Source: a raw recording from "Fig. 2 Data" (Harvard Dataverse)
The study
The authors characterize how long fluorescent proteins take to mature in living cells. In this one experiment, three bacterial strains (E. coli, inferred) share an agarose microfluidic chip: mut1 and mut2 (inferred GFPmut1 and GFPmut2) and MG (inferred non-fluorescent MG1655 parent, an autofluorescence control).

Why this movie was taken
It is one of 20 tracks cropped by the authors from five fields, a collection for comparing strains; it was not chosen for any event. It shows mut2, field 3, track 5; promoter not recorded. The track is 100 µm long and 1.2 µm deep, with flow gutters at its ends (layout inferred). M9-based medium, logged 34.5 (°C inferred). Top panel: phase contrast, cells dark. Bottom: GFP-channel fluorescence of the same place and time, including autofluorescence. 138 frames, one every 3 min (minutes inferred), 0 to 411 min; 0.099 µm per pixel. No stimulus or medium switch is recorded. Fluorescence is smoothed and background-subtracted per frame, with fixed contrast and no bleaching correction; uneven glow can remain. Loose cells outside the track may be another strain.

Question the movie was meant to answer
How do the cells' growth, division, position and GFP-channel brightness behave over time, and do they differ between cells?

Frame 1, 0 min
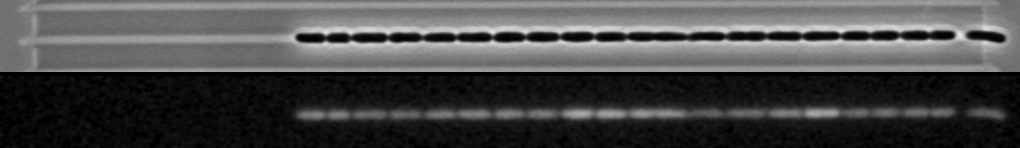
The system is a single-file chain of rod-shaped bacteria, probably E. coli carrying GFPmut2, growing in an agarose track narrow enough to keep the rods end to end. In such tracks, nutrients reach the cells through the medium and gel. Each rod lengthens along its side wall, copies and separates its chromosome, then builds a septum at mid-cell. Because every cell elongates, growth adds up along the file, pushing end cells farthest and eventually out into the gutters, where flow can carry them off.

GFP brightness reflects a balance: synthesis and maturation add fluorescent protein, while growth and division dilute it. GFPmut2 is known to mature within minutes, so its level should follow expression closely. With no switch recorded, the movie tests how steady growth and brightness are, and how far cells differ.

At the start, about 20 rods, each roughly 3 µm long, fill some two-thirds of the track, leaving one end empty to grow into. Constrictions and closely abutting poles suggest recent or ongoing divisions, though one frame cannot show growth. A separate rod at the opposite mouth may be another strain. All cells fluoresce, but unevenly: a mid-chain group and one farther along are brighter, perhaps through shared ancestry, though uneven background could contribute.

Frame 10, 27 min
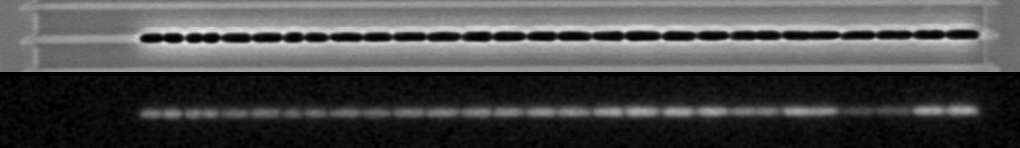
The file grows along its whole length and pushes outward at both ends. Its free end has advanced about 15 µm into the empty track, and the chain now spans roughly 82 µm versus 65 µm at the start, even though cells have been lost from the other mouth. The stretch that can be followed throughout lengthened about 1.8-fold, a doubling time near 31 min, but not evenly: the four lineages nearest the free end grew only about 1.5-fold while those just behind them grew about 1.9-fold, so the leading cells are probably in a slower physiological state. Many rods pinched and separated; the leading two became four, each dividing about once.

The loose rod had gone by 3 min, and the chain's own end cells were then expelled, including descendants of the original bright cell nearest that mouth. The bright pair there now descends from its neighbourhood: its mother was only middling, so this lineage seems to have brightened.

Next to them, a dim cell divided into equally dim daughters. The dimness travelled with them, favouring shared ancestry over uneven background. Sisters probably inherit similar GFP concentrations and expression states.

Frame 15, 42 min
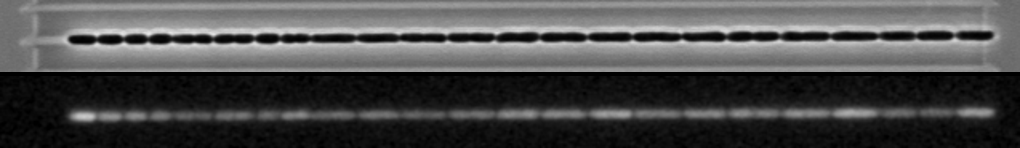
The file keeps growing at an undiminished pace, with most cells now elongating rather than dividing. The retained part lengthened about 1.4-fold in 15 min, a doubling time near 32 min, while only about four of its 23 cells began to pinch in two. Mean length therefore rose, as expected after the earlier wave of divisions. About three-quarters of the added length went toward the occupied mouth, which lost five cells one at a time: both bright end cells, the dim sisters, then one of the next bright pair. The free end advanced only about 7 µm. The cells there again elongated more slowly, about 1.3-fold against 1.4-fold farther in, which contributes to this asymmetry; unequal drag may add to it.

The leading cell brightened, most clearly after 36 min, while its sister behind did so only slightly. Since it also lengthened, its GFP synthesis probably outpaced dilution, perhaps through a random expression burst. Uneven background near the mouth remains possible. This qualifies the earlier note: sisters may start alike but can soon diverge.

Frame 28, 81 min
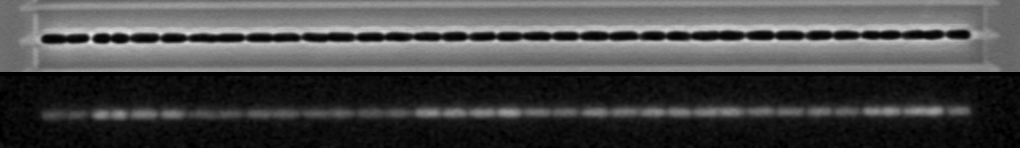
The file now fills the track and has become a steady-state lineage filter, in which growth is matched by loss at both mouths. The free end reached its mouth by 48 min, and roughly seven lineages left there while a similar number left opposite. The descendants still present lengthened about 2.3-fold since 42 min, again a doubling time near 33 min. Many mid-file cells pinched around 45–51 min, elongated by 66 min and pinched again by 75–81 min, so their cycles remain partly aligned, probably through recent common ancestry.

The bright leader was expelled between 48 and 54 min. Dimmer successors stood near the same mouth, which weakens the uneven-background explanation. A bright mid-chain cell stayed bright through division and about 28 µm of travel, supporting inherited GFP levels.

Near the former free end, one dim cell brightened while growing only about 1.5-fold, and pinched into unusually short daughters. Its neighbour grew well over twofold and dimmed steadily, to little more than half its starting level. Slower dilution probably contributed to the brightening, although increased synthesis is also possible.

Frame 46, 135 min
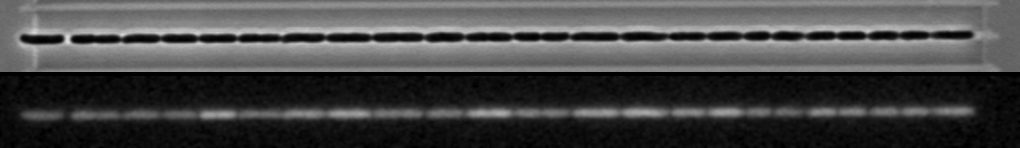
The file remains a growth-driven lineage filter, and its division rhythm persists. Cells elongated through 90–99 min, mostly divided around 105–114 min, then lengthened again. Because the track's capacity is fixed, elongation pushes neighbours out: the file fell from about 35 cells to 25, recovered to the mid-30s, then fell again. The retained lineages lengthened about 2.9-fold, a doubling time near 35 min, so growth continues almost unchanged.

Roughly a dozen of the cells present at 81 min still have descendants here; more lineages left through the originally occupied mouth than opposite. The short, bright daughters near the former free end again grew slowly, with a doubling time over an hour, and were expelled after 99 min.

A bright mid-chain cell passed its brightness to its daughters across about 27 µm of travel. One neighbour brightened while growing over threefold, so its GFP synthesis probably rose; the other dimmed despite slower growth, suggesting synthesis fell. Inherited brightness therefore fades as expression fluctuates, and bright cells have emerged from a formerly dim stretch.

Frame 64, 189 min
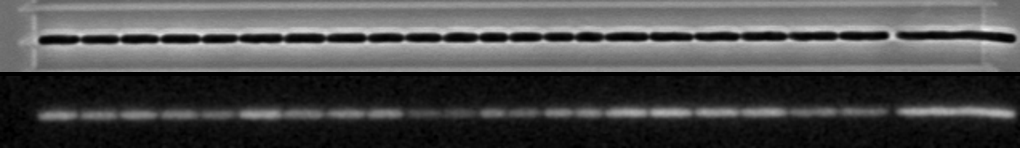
Growth and division have come apart in one lineage while the rest of the file continues as before. A fairly bright mid-chain cell failed to pinch when its equally bright outward neighbour divided around 144–147 min, and reached about 9 µm by 162 min. By 165 min it had begun to divide off-centre, cutting off a roughly 3 µm daughter on its outward side. The long remainder then grew from about 7 to 12 µm without an obvious septum and now projects from the mouth; its shorter daughter has been expelled. It elongated at least as fast as the file, with a doubling time near 30 min, so septation rather than elongation was impaired. DNA damage or a chance septum fault could explain this. It also brightened slightly, so GFP synthesis at least matched dilution.

About nine of the cells at 135 min still have descendants here. A below-average cell near the point where outward flow reverses stayed almost in place; both daughter branches stayed dim until about 171 min, after which one faded further while the other held its level.

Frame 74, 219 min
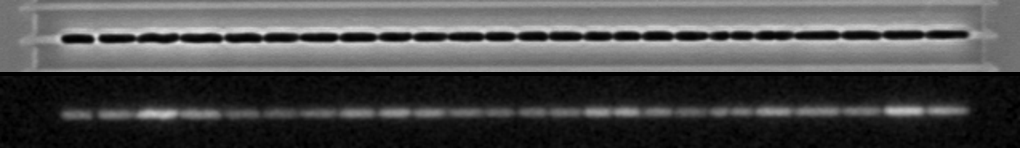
The septation defect has left the system: the filament was expelled between 195 and 198 min, before any clear separation into daughters could be seen. The dim cells directly behind it divided normally by 195 min, so the fault belonged to that lineage rather than to conditions near the mouth. Elsewhere the division rhythm continued, with most cells pinching around 198–207 min and then elongating, while losses at both mouths cut the file from about 30 cells to 26. The 13 lineages still present lengthened about 1.8-fold, a doubling time near 35 min. Two adjacent lineages were an exception: they grew only about 1.4-fold and divided into daughters of about 2 µm, beside neighbours that nearly doubled.

Two bright cells, now near opposite ends, show how quickly inherited GFP levels separate. Each divided into fairly similar daughters, but one sister is now clearly brighter. In the pair near the originally occupied mouth, both sisters grew about equally, roughly 1.4-fold since 204 min, so unequal dilution cannot explain the split. Random differences in GFP synthesis are likelier. The dim mid-file lineages, by contrast, divided and partly recovered, from about half the file's mean GFP to about three-quarters, although they grew 1.8-fold; their synthesis must have outpaced dilution.

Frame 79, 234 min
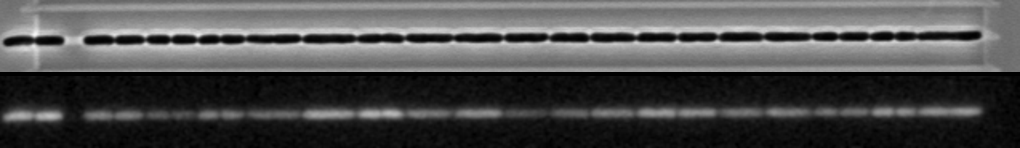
The file is entering another division wave, staggered between lineages. Near one mouth, a bright cell and the three dimmer cells behind it constricted at mid-cell between about 225 and 231 min, while most of the central file was still elongating. The 19 lineages behind the bright cell lengthened about 1.36-fold, a doubling time near 34 min, so growth remains steady. That growth expelled two cells from this mouth and three opposite, including the other bright cell.

The surviving bright cell produced similarly bright daughters, now leaving the mouth as a pair with a gap of about 2 µm behind them; flow may be helping to pull them away. Its dimmer inner neighbour, its sister, divided into dimmer daughters, so their split in GFP level has persisted through another division.

Closer to mid-file, a middling cell brightened progressively after 222 min while lengthening about 1.4-fold. Its GFP synthesis therefore probably rose faster than growth diluted the protein. A below-average cell farther along also lengthened about 1.4-fold but faded steadily, about as much as dilution with little new GFP would predict, so similar growth accompanies very different expression.

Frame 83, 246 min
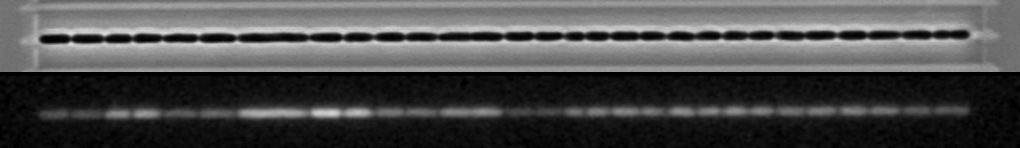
The division wave has now passed through mid-file without changing the growth rate. Of the 12 long cells there at 234 min, eleven have pinched into daughters by 246 min, mostly between 237 and 240 min. The retained lineages lengthened about 1.29-fold, again a doubling time near 33 min. That growth cleared the bright pair and then its two dimmer neighbours, one at a time, from one mouth, and the last three or so cells from the other.

One bright cell is the exception and has reached about 7 µm undivided. It shows at most a shallow waist near its middle and has kept pace with the file, so septation is late rather than clearly blocked.

The bright cell beside it divided into daughters that are now the brightest in the file, despite lengthening about 1.4-fold, so its GFP synthesis probably stayed high. The dim cell near the flow-reversal point grew about as much and divided into equally dim daughters: growth differences cannot explain this contrast. One middling pair brightened modestly while growing only about 1.2-fold, so slower dilution may have contributed there.

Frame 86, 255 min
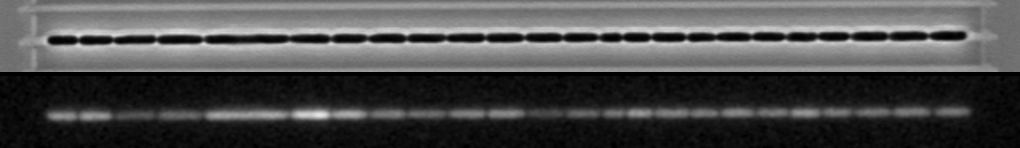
The file has moved back into its elongation phase, so it is lengthening without adding many cells. The 24 cells retained from 246 min grew about 1.2-fold, a doubling time near 33 min. Two dim cells left one mouth and the last three lineages left the other. At 252 min a dim cell protruding from its mouth is present in phase contrast but absent from the matching GFP image, so expulsion can be abrupt, probably because flow catches the exposed cell.

The bright undivided cell has grown from about 7 to 8.5 µm at the file's pace. The shallow waist near its middle has not deepened since 243 min, whereas neighbouring cells completed their constriction within about 9 min. Its septation is now conspicuously late, resembling the earlier filament, and an attempt at mid-cell may have stalled, though a slow division is still possible.

Next to it, the brightest sisters are diverging: one has brightened further while the other has dimmed slightly, although they have grown about equally. Dilution therefore cannot separate them, and their GFP synthesis rates have probably moved apart.

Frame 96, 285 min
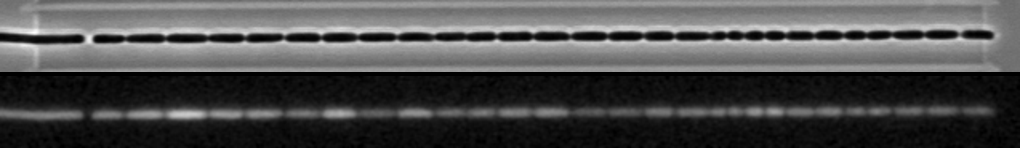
The late-dividing bright cell can septate after all, but it does so off-centre. It reached about 9.8 µm by 261 min, then cut off a roughly 3 µm outward daughter by 264 min. The remainder regrew to about 11 µm, constricted by 279 min and by 285 min had released a similar daughter on its inner side. Each cut falls about a quarter of the way along. In filaments of uropathogenic E. coli, division rings form and dissolve repeatedly and about three-quarters of first divisions fall away from mid-cell (PMC9233674); here too initiation was probably delayed rather than elongation stopped. The remaining long cell now projects from the mouth, and its first daughter has left. This lineage dimmed, so GFP synthesis lagged behind growth.

Elsewhere a division wave passed between about 264 and 276 min. The central lineages lengthened about 1.9-fold, a doubling time near 33 min. Two adjacent sister cells lagged, at roughly 1.4- to 1.5-fold, yet divided into daughters of about 2 µm or less. Their GFP changed little, so slower dilution alone does not set GFP level.

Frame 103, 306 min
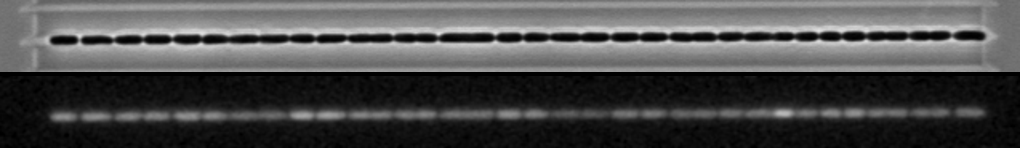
The file keeps growing steadily, but a slow-growing lineage has become distinct within it. The 13 central lineages lengthened about 1.55-fold, a doubling time near 33 min, and nearly all pinched between about 297 and 306 min; one near mid-file remains undivided at roughly 5.4 µm. By contrast, the four short daughters of the earlier laggards lengthened only about 1.25-fold together and have not divided. Cells just outward of them grew normally, so local conditions are an unlikely cause; slow growth was probably inherited.

One of the four became the file's brightest cell by 306 min, while its adjacent, probable sister stayed dim. Slow dilution may have helped, but a burst of GFP synthesis is likelier to explain the difference.

The formerly late-dividing cell bent at the mouth by 288 min and was gone by 291 min, without another visible division; flow probably caught its exposed end. Four more lineages followed there, including a bright one, and four left opposite. The dim cell near flow reversal again produced dim daughters.

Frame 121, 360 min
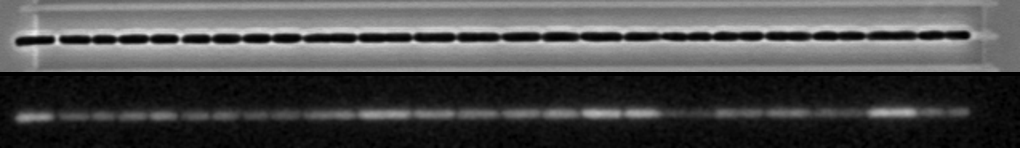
A delayed mid-file cell regained normal size by dividing twice in quick succession. Undivided at 306 min, it reached roughly 10 µm, separated near its middle by about 330 min, constricted again in both halves by 342 min and yielded four cells of about 3.5–4.5 µm by 351 min. Its elongation kept at least the file's pace, so division was postponed, not growth. In uropathogenic E. coli, daughters released from filaments likewise divide again within about 15 min (PMC9233674); chromosomes already segregated probably made the rapid second division possible here.

Ten of the 33 cells at 306 min still have descendants; the nine complete lineages lengthened about 3.1-fold, a doubling time near 33 min. The slow-growing lineage, including the brightest cell, was expelled by 330 min without visible further division.

Beside the recovered cells, two adjacent lineages each grew about threefold, but one became clearly brighter. The neighbouring dim lineage split into dim and middling branches despite similar growth. GFP synthesis, rather than dilution, probably separates these levels.

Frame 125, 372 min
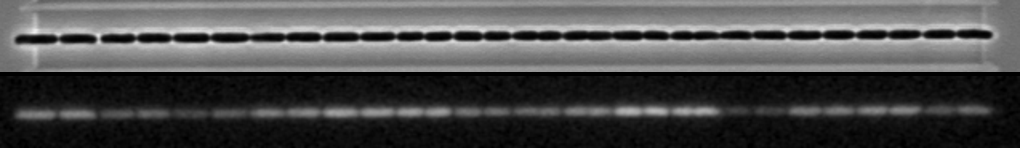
The file keeps doubling steadily while a division wave passes through its middle. About eight of the 21 retained cells, mainly the long central ones, split into daughters, mostly between 363 and 372 min; the shorter cells on both flanks, apparently from earlier divisions, mostly elongated without dividing. Together these lineages lengthened about 1.3-fold, a doubling time near 31 min and close to earlier estimates. Staggered septation therefore changes cell number locally without altering growth.

That growth pushed three lineages out of each mouth. A bright cell near one mouth divided just before leaving. Both daughters were equally bright, and they were lost together between 369 and 372 min, probably because flow caught the exposed outer cell and its sister followed.

The two brightest inner cells yielded four similarly bright daughters while lengthening about 1.35-fold. The dim pair touching them lengthened about 1.3-fold without dividing and stayed dim. With medium and dilution so similar, the contrast most likely reflects a sustained, inherited difference in GFP synthesis.

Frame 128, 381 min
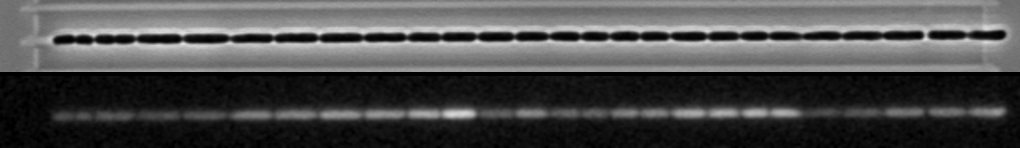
The file has returned to elongation, and two freshly divided pairs are splitting in GFP level. The 25 lineages retained from 372 min lengthened about 1.2-fold, a doubling time near 33 min. That growth cleared two moderately bright cells from one mouth and three from the other. Only three cells separated: a middling 5 µm cell beyond mid-file, which had been late in the previous wave and pinched from 375 min, and the two dim cells now next to the first mouth, which had constricted by 381 min into halves of roughly 2 µm. Similar or longer cells behind that dim pair have not divided, so septation here is not set by a single length.

Near mid-file, one of two similarly bright sisters brightened from 378 min to become the brightest cell in the file, although it grew about 1.24-fold, as much as its partner. In the pair touching it, the outer cell brightened moderately while its neighbour faded slightly. Dilution cannot explain the brightest cell, so separate bursts of GFP synthesis are likely. The four bright cells and the dim pair beside them kept their contrast.

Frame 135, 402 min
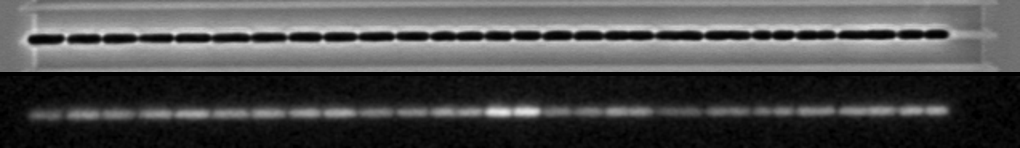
The file has gone through a division wave while elongating at its usual rate. The 15 lineages fully retained from 381 min lengthened about 1.58-fold, a doubling time near 32 min. Most cells from mid-file toward the originally free mouth split between 390 and 396 min. The four short cells at that mouth were lost without dividing again. Opposite, seven lineages left, including the dim pair and then the outer two of the four bright cells. The outermost bright cell bent at the mouth at 399 min and both were gone by 402 min, so flow probably caught it.

The brightest cell split by 396 min into equally bright daughters, after about 1.5-fold growth. GFP synthesis therefore probably stayed high rather than ending in a brief burst. The lineage two places outward dimmed while growing only slightly more than its still-bright neighbour, suggesting reduced synthesis. Beyond mid-file, two adjacent dim cells grew similarly without clearly dividing; one brightened modestly and one stayed dim.

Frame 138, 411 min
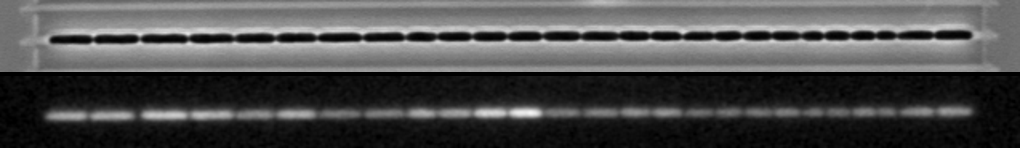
The file ends the movie still doubling steadily, now mainly in an elongation phase. The lineages retained from 402 min lengthened about 1.22-fold, a doubling time near 31 min. Three cells left the originally free mouth one at a time and two left the other. The new separations are in three late cells: the two dim cells beyond mid-file and a longer bright cell of about 6 µm near the originally occupied mouth. All had pinched into daughters by 411 min, so their septation was delayed rather than blocked. The two dim cells' earlier brightness difference has largely faded.

The brightest sisters lie close to where outward flow reverses, so they barely moved. Both grew about 1.2-fold, yet from 408 min one became brighter, probably because their GFP synthesis diverged. Toward the originally free mouth, one middling cell brightened and another two places inward dimmed, again with similar growth.

Across the movie, most lineages shared a nearly constant growth rate, apart from a few slow lineages of short cells, while division timing and GFP levels varied more. A cell's relative brightness still correlates with that of its descendants at about 0.5 after one doubling and 0.2 after two. Growth over 15 min did not predict the change in GFP, so fluctuating synthesis, rather than uneven dilution, probably erodes the inheritance.

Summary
The bacterial file works as a growth-driven lineage filter. Each rod elongates along its length and divides, and the summed growth pushes its neighbours toward both mouths, where cells are lost. At 0 min about 20 rods filled two-thirds of the track. The file reached its free end by 48 min and thereafter held roughly 23–36 cells, with growth balanced by expulsion. Most retained lineages kept a doubling time near 31–35 min through 411 min. Division came in partly aligned waves (for example around 45, 81, 111, 207, 240, 273 and 303 min), spaced by about one doubling time. A second mut2 track in the same field was not in phase, so recent common ancestry is a likelier cause than a shared external cue. Lineages near the point where outward flow reverses stayed longest, so position determined which descendants remained. Septation was less regular than elongation: one lineage filamented from about 147 min and was expelled by 198 min, while others divided late between 246 and 351 min. GFP levels passed through divisions, then diverged, probably as synthesis fluctuated against growth dilution.

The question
The movie answers the question partly. Growth is clear: most lineages doubled every 31–35 min to the end, though a few slow ones took about 50–65 min. Division varied more, with delayed cells at 189, 246–285 and 306–351 min. Position is clear too: the file filled the track between 0 and 48 min, then moved outward from a near-stationary zone that wandered through mid-track. GFP-channel brightness differed between cells throughout; adjacent cells contrast strongly at 246, 360 and 411 min, and the contrasts travelled with lineages. Autofluorescence cannot explain them: the non-fluorescent parent gives about a fifth of this file's mean signal, and even the dimmest cells here lie about twofold or more above it. Nor can uneven glow, since average brightness is nearly flat along the track, and no steady decline suggests bleaching. The causes remain inferred, because synthesis was not measured separately. One mut2 track also cannot compare strains or reveal maturation time, since expression was never interrupted.

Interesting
First, late-dividing cells cut off short daughters off-centre (about 165, 264 and 285 min), while a roughly 10 µm cell divided near its middle, then in both halves (330–351 min). Similar off-centre first divisions and rapid second ones occur in uropathogenic filaments (PMC9233674). Segregated nucleoids and Min patterning may position these septa. The sequence is fairly certain, the mechanism not; labelled nucleoids, FtsZ and an SOS reporter would test it.

Second, slow-growing lineages of short cells arose more than once: near the free end until about 105 min, in two adjacent lineages at 189–225 min, and in a third whose daughters were about 2 µm or less by 273 min and were lost by 330 min. Each lay beside normally growing cells. A lineage's growth in one half hour predicted the next fairly well (correlation about 0.7), which suggests an inherited physiological state; recurrence makes a single mutation less likely. I am fairly sure of the inheritance, less of the cause; recovering and regrowing such cells would test for mutation.

Third, dim and bright states lasted about a generation, with brightness correlation near 0.5 after one doubling and 0.2 after two, yet sisters with similar growth diverged (219, 411 min), and growth did not predict GFP change. This suggests expression memory with random bursts. I am fairly sure of the pattern, less of the cause; a second reporter from an identical promoter, with many pedigrees, could separate gene-specific from cell-wide fluctuations.

